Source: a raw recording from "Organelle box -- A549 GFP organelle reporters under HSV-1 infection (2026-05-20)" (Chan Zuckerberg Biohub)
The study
Live A549 human lung adenocarcinoma cells, each well carrying one of eight GFP-tagged organelle markers, are left uninfected or infected with mCherry-tagged herpes simplex virus 1 (HSV-1) at MOI 3 and imaged on a spinning-disk confocal. The collection pairs label-free phase with organelle, nuclear and virus signals.

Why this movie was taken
It is one field of the uninfected control (well A5) for the GFP-RPL36 marker; other fields show the same well or an infected well (B5). Four panels: top left, GFP-RPL36 (marker for ribosomes), the archive's maximum projection, which may not span the whole cell depth; top right, label-free phase reconstructed from brightfield, one plane; bottom left, the virus's mCherry channel, one plane (no virus was added here); bottom right, Hoechst (DNA), one plane. Eight frames at 0, 3, 6, 9, 12, 15, 18 and 21 h after virus was added to the infected wells; 0.349 µm per pixel. Cells can move, divide or detach unseen between frames. Fluorescence is reduced in size, with gamma 0.7 and fixed contrast; the brightest parts can saturate. No bleaching, drift or focus correction was added. Fields of one well may overlap and are not independent replicates.

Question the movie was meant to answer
How do the ribosome marker, nuclei and cell shape look over 21 h without virus, for comparison with infected wells?

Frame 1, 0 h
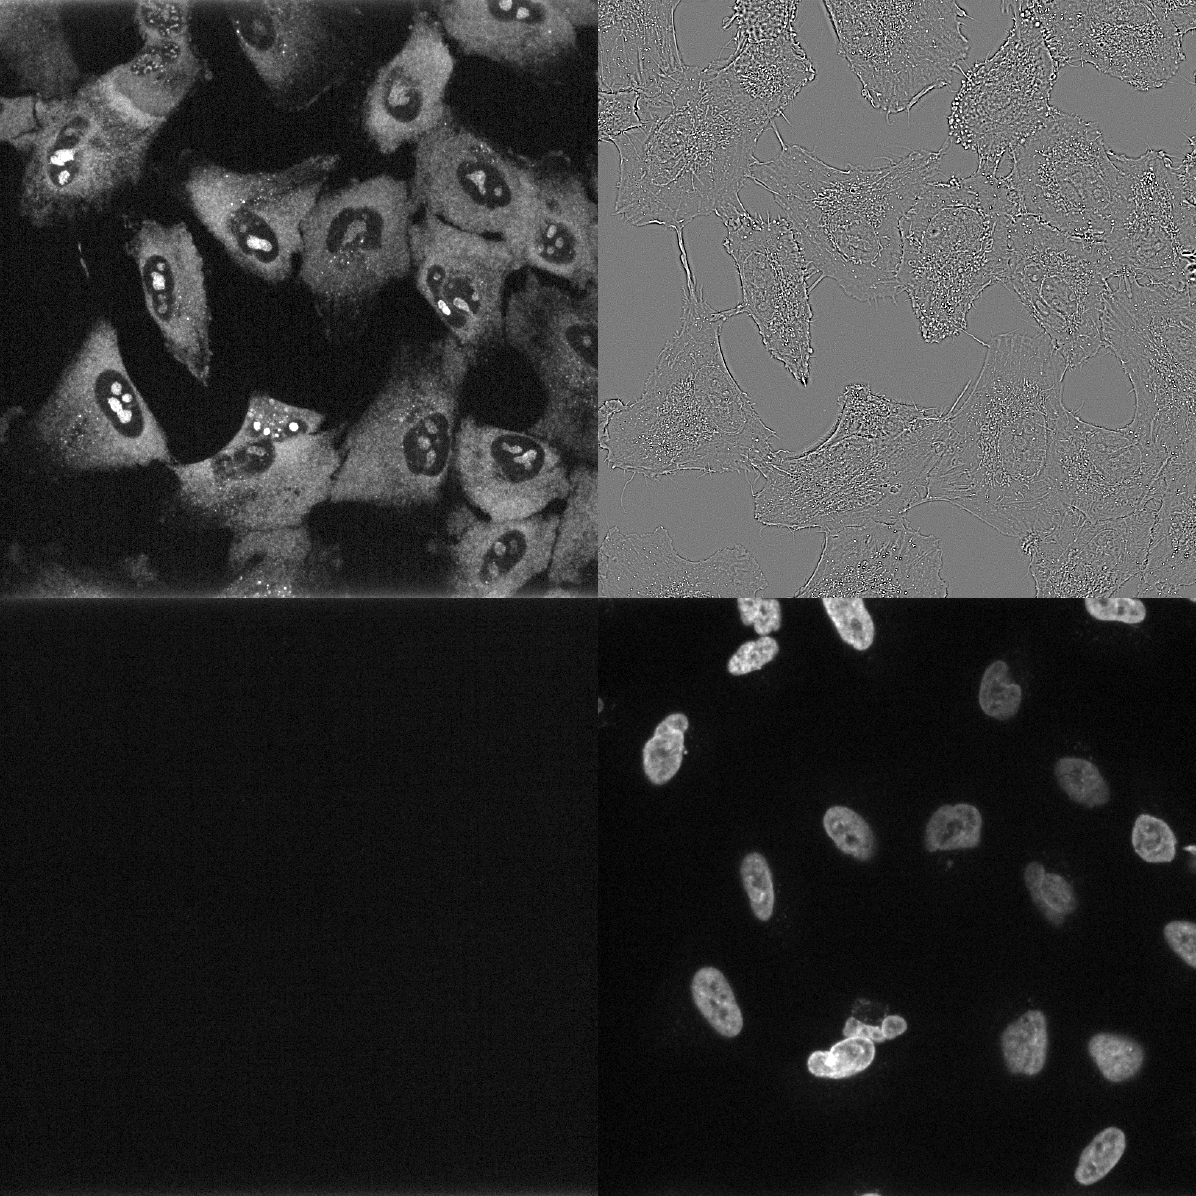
These are A549 lung adenocarcinoma cells making GFP-RPL36, a protein of the large (60S) ribosomal subunit. Ribosomal proteins are known to be made in the cytoplasm, imported into the nucleus and assembled with rRNA in nucleoli, after which the subunits are exported to translate mRNA. The marker therefore shows both the factory and the product. In other work, HSV-1 disassembles nucleoli, pushes host chromatin aside and suppresses host protein synthesis (PMC13757682); this uninfected well shows what these cells do over 21 h without virus.

At the start, most cells look consistent with active ribosome production: GFP-RPL36 is concentrated in one to several nucleoli, sparse in the surrounding nucleoplasm and abundant through the cytoplasm. Hoechst shows mostly smooth interphase nuclei with DNA-poor gaps where nucleoli would sit, and no clear mitotic figure. A pair at the upper edge probably divided recently: both nuclei stain brightly and carry many small scattered marker foci, as expected while nucleoli reassemble. The cells are spread and subconfluent, with broad lamellae and thin processes reaching across open gaps. The mCherry channel is dark, as expected without virus.

Abnormal nuclei exist here without infection. Near the bottom of the group, a small granular cell holds several nuclear bodies and round, bright GFP foci, so it is probably micronucleated by faulty division or dying; its neighbour has an intensely stained, lobed nucleus. Right of centre, another cell's nucleus is split into several overlapping bodies, each with marker-rich nucleoli.

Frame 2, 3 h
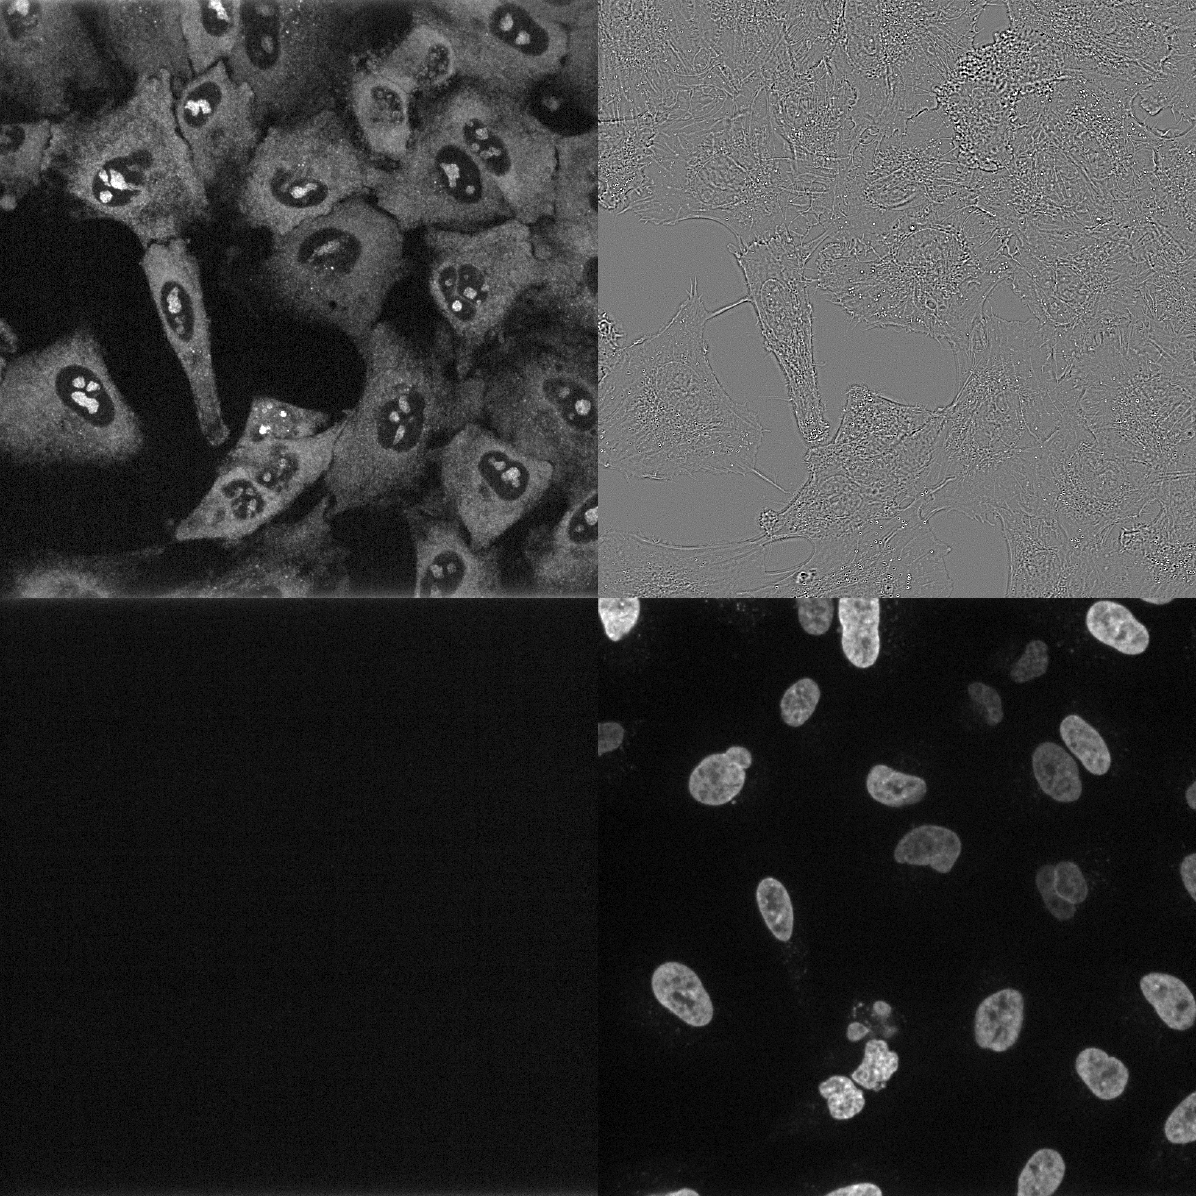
Two cells have probably divided between frames. The intensely stained, lobed nucleus near the bottom of the group has given way to two compact nuclei with granular chromatin. GFP-RPL36 is dim and patchy inside both, as expected while nucleoli, which normally disassemble in mitosis, are rebuilding in early G1. Higher up, two small nuclei with similarly faint nucleoli lie where one indented nucleus was. No mitotic figure was caught, so amitotic splitting or cells moving in remain possible, especially for the lobed nucleus.

The young pair at the upper edge seems further along: the two nuclei now near its place have large, bright nucleoli instead of many small foci, so nucleolar rebuilding probably finished within 3 h. The micronucleated cell keeps its small nuclear bodies and bright GFP foci beside the new daughters.

Elsewhere ribosome production looks sustained, with strong nucleolar marker and a filled cytoplasm. Migration continues: a spindle-shaped cell has stretched a tail toward the bottom group, and spreading or incoming cells have closed many upper gaps. The mCherry channel stays dark.

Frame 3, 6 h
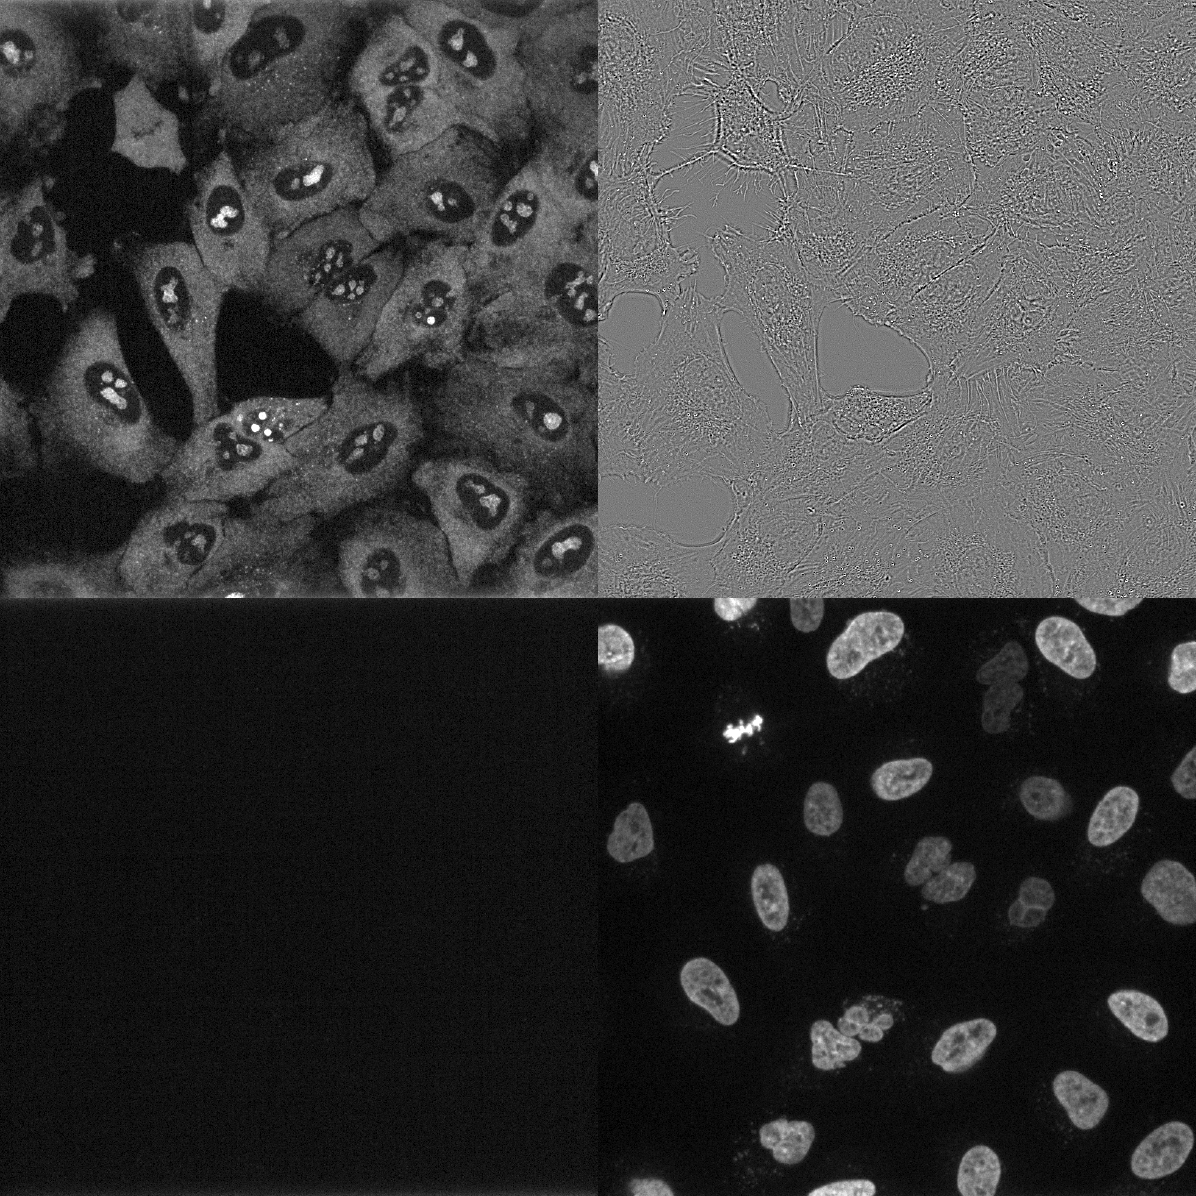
A cell near the upper left is now in mitosis, the first figure caught directly. Its DNA is packed into a ragged bar resembling a metaphase plate, and GFP-RPL36 fills the cell with no nucleus or nucleolus, because the envelope has broken down and the ribosome factory has been dismantled. The marker is about a quarter lower over the plate than beside it, so packed chromosomes seem to exclude ribosomal material and no clear coat of this protein is seen on them. The cell has pulled in its margin, leaving thin fibres in phase and helping open a gap beside it.

Earlier divisions are better supported. The two bottom daughters have moved apart, and their nuclei again exclude most marker around rebuilding nucleoli. In the upper pair, nucleoli are now clearer and the cytoplasm has spread, as expected when G1 cells restart ribosome production. Two smaller nuclei with several nucleoli each replace the central indented one, probably another unseen division.

The micronucleated cell persists with several bright GFP foci, so it has not quickly disintegrated. The mCherry channel stays dark.

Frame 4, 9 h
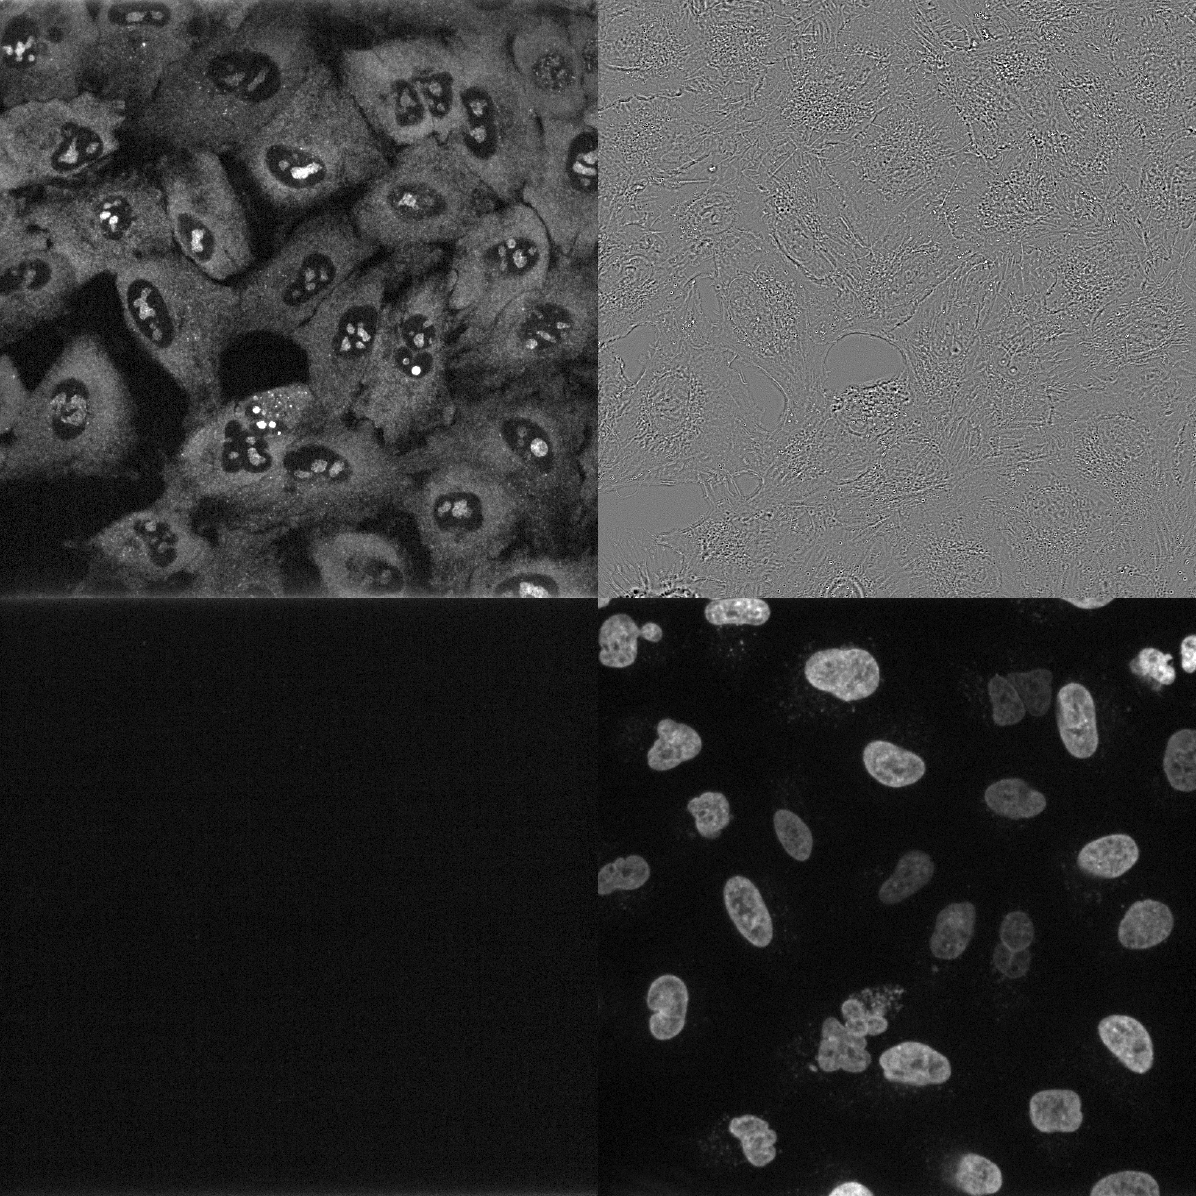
The cell in mitosis at 6 h has probably finished dividing and restarted ribosome production. Two lobed nuclei now lie near its position, each with GFP-RPL36 in nucleoli and excluded from the nucleoplasm, and spread cytoplasm has filled much of the gap. Three hours is enough to reseal nuclei and rebuild nucleoli. The lobing perhaps reflects chromosomes enclosed unevenly, as the ragged plate might predict.

At the upper right edge, a lumpy, intensely stained nucleus holds only weak, patchy nucleolar marker, resembling the early-G1 nuclei at 3 h. Another bright nucleus beside it, cut off by the field, suggests a recent division.

The central daughters have separated, supporting division. The upper pair's nuclei now touch, and no cell boundary shows between them. They may be daughters still closely apposed, or one binucleate cell whose cytokinesis failed; this frame cannot decide.

The micronucleated cell retains its bright foci, its cytoplasm granular in phase. The mCherry channel stays dark, so these nuclear irregularities occur without added virus.

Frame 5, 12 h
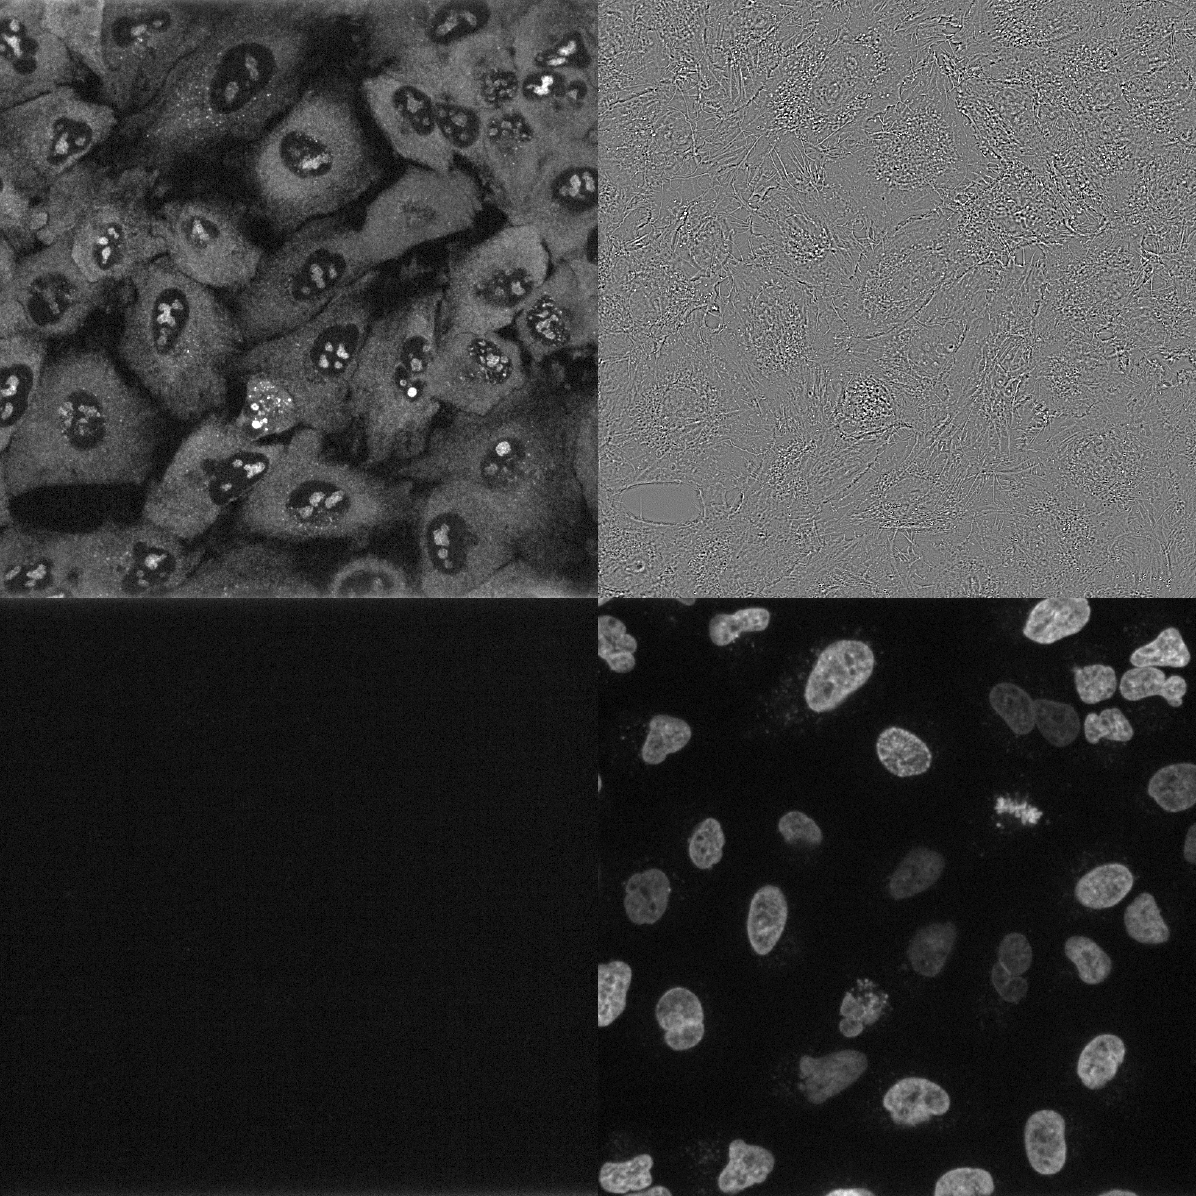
Division continues in this uninfected layer. A cell right of centre that had an interphase nucleus at 9 h is now in mitosis: its DNA forms a ragged plate with a few specks outside it, perhaps unaligned chromosomes or only stained cytoplasmic puncta, and GFP-RPL36 fills the cell but is again reduced over the plate. An upper central cell is probably in prophase: its chromatin has coarsened into threads and its nucleolar marker has dimmed, while the nucleus still excludes the cytoplasmic pool, so the envelope is not yet open.

Two more divisions probably passed unseen at the right. Near the upper right edge, two compact nuclei replace one elongated nucleus; lower down, two stand where there was one. All four carry GFP-RPL36 in many small, scattered foci, as expected while nucleoli reassemble in early G1.

The upper pair's nuclei have enlarged side by side, which fits either late-separating daughters or a binucleate cell.

The micronucleated cell has rounded and stays coarsely granular in phase, with its neighbour's lobed nucleus moved away. It is probably stressed or dying. Spreading cells have closed the gap beside it and shrunk the lower-left one. The mCherry channel stays dark.

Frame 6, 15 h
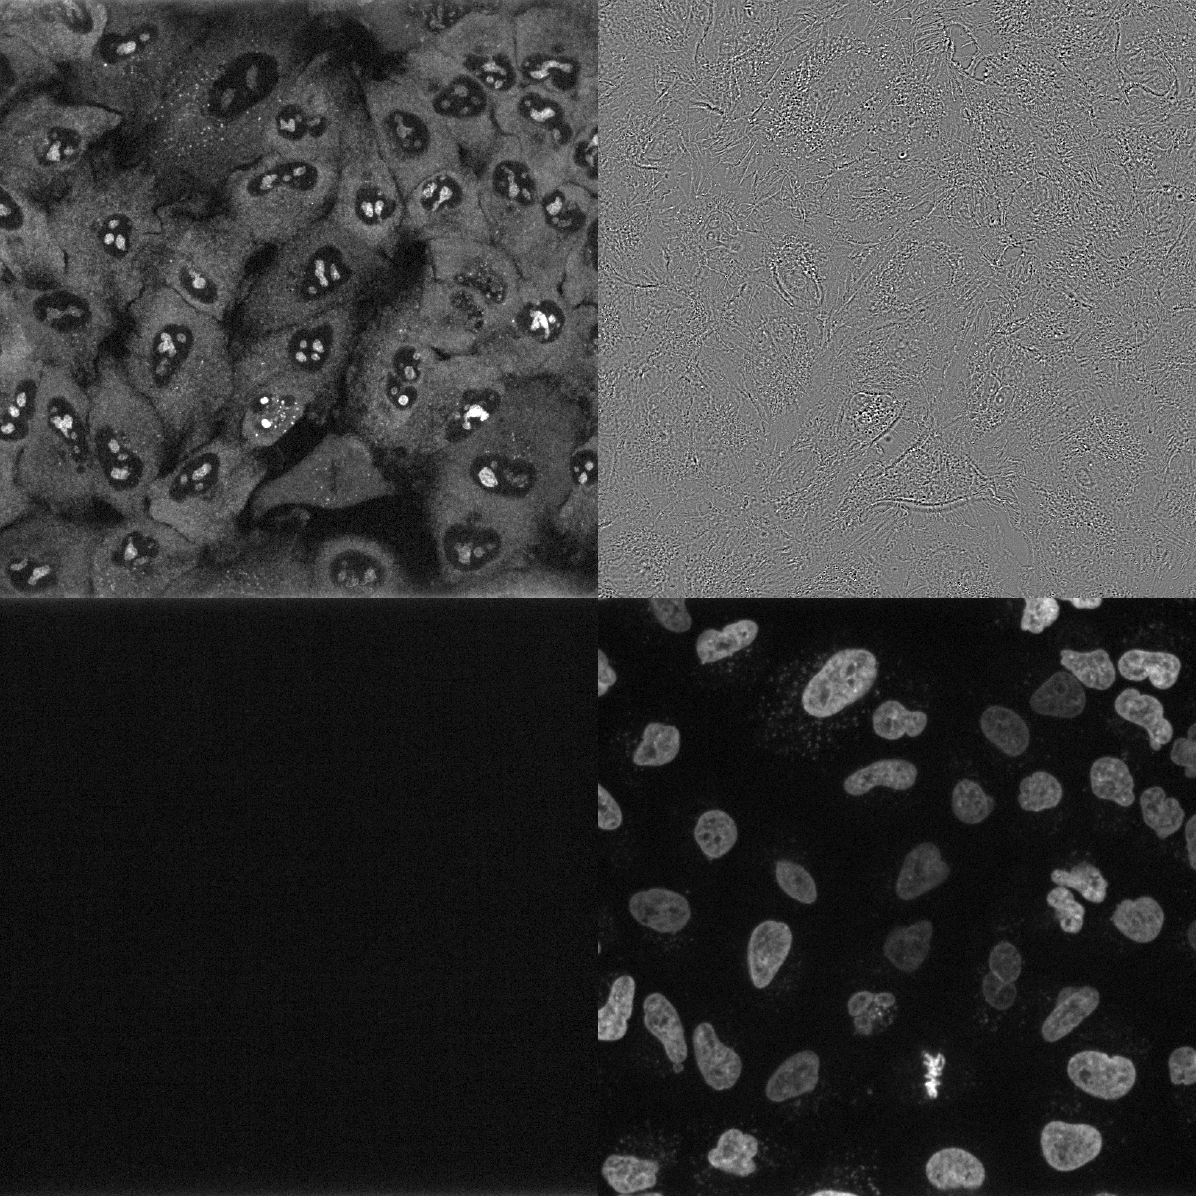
Division and nucleolar rebuilding are running side by side. The cell in metaphase at 12 h has probably divided: two rounded nuclei lie near its position, already with compact, GFP-RPL36-rich nucleoli. The lower right pair's many small foci have merged into a few large bodies, as expected when rRNA synthesis resumes and prenucleolar material gathers around the rDNA.

The probable prophase cell at upper centre has been replaced by two nuclei with nucleoli, so it has likely gone through mitosis within 3 h, and a pair has also replaced a single bilobed nucleus at lower left. At the right, two lobed, intensely stained nuclei replace one; their marker is dim and scattered, so these daughters are probably younger. Near the bottom, another cell is in metaphase, its margin withdrawn to open a gap, while spreading neighbours have closed the lower-left one.

The upper pair's nuclei have moved apart, which favours slow-separating daughters over a binucleate cell. The micronucleated cell persists with its bright foci, so it may be stressed rather than promptly dying. The mCherry channel stays dark.

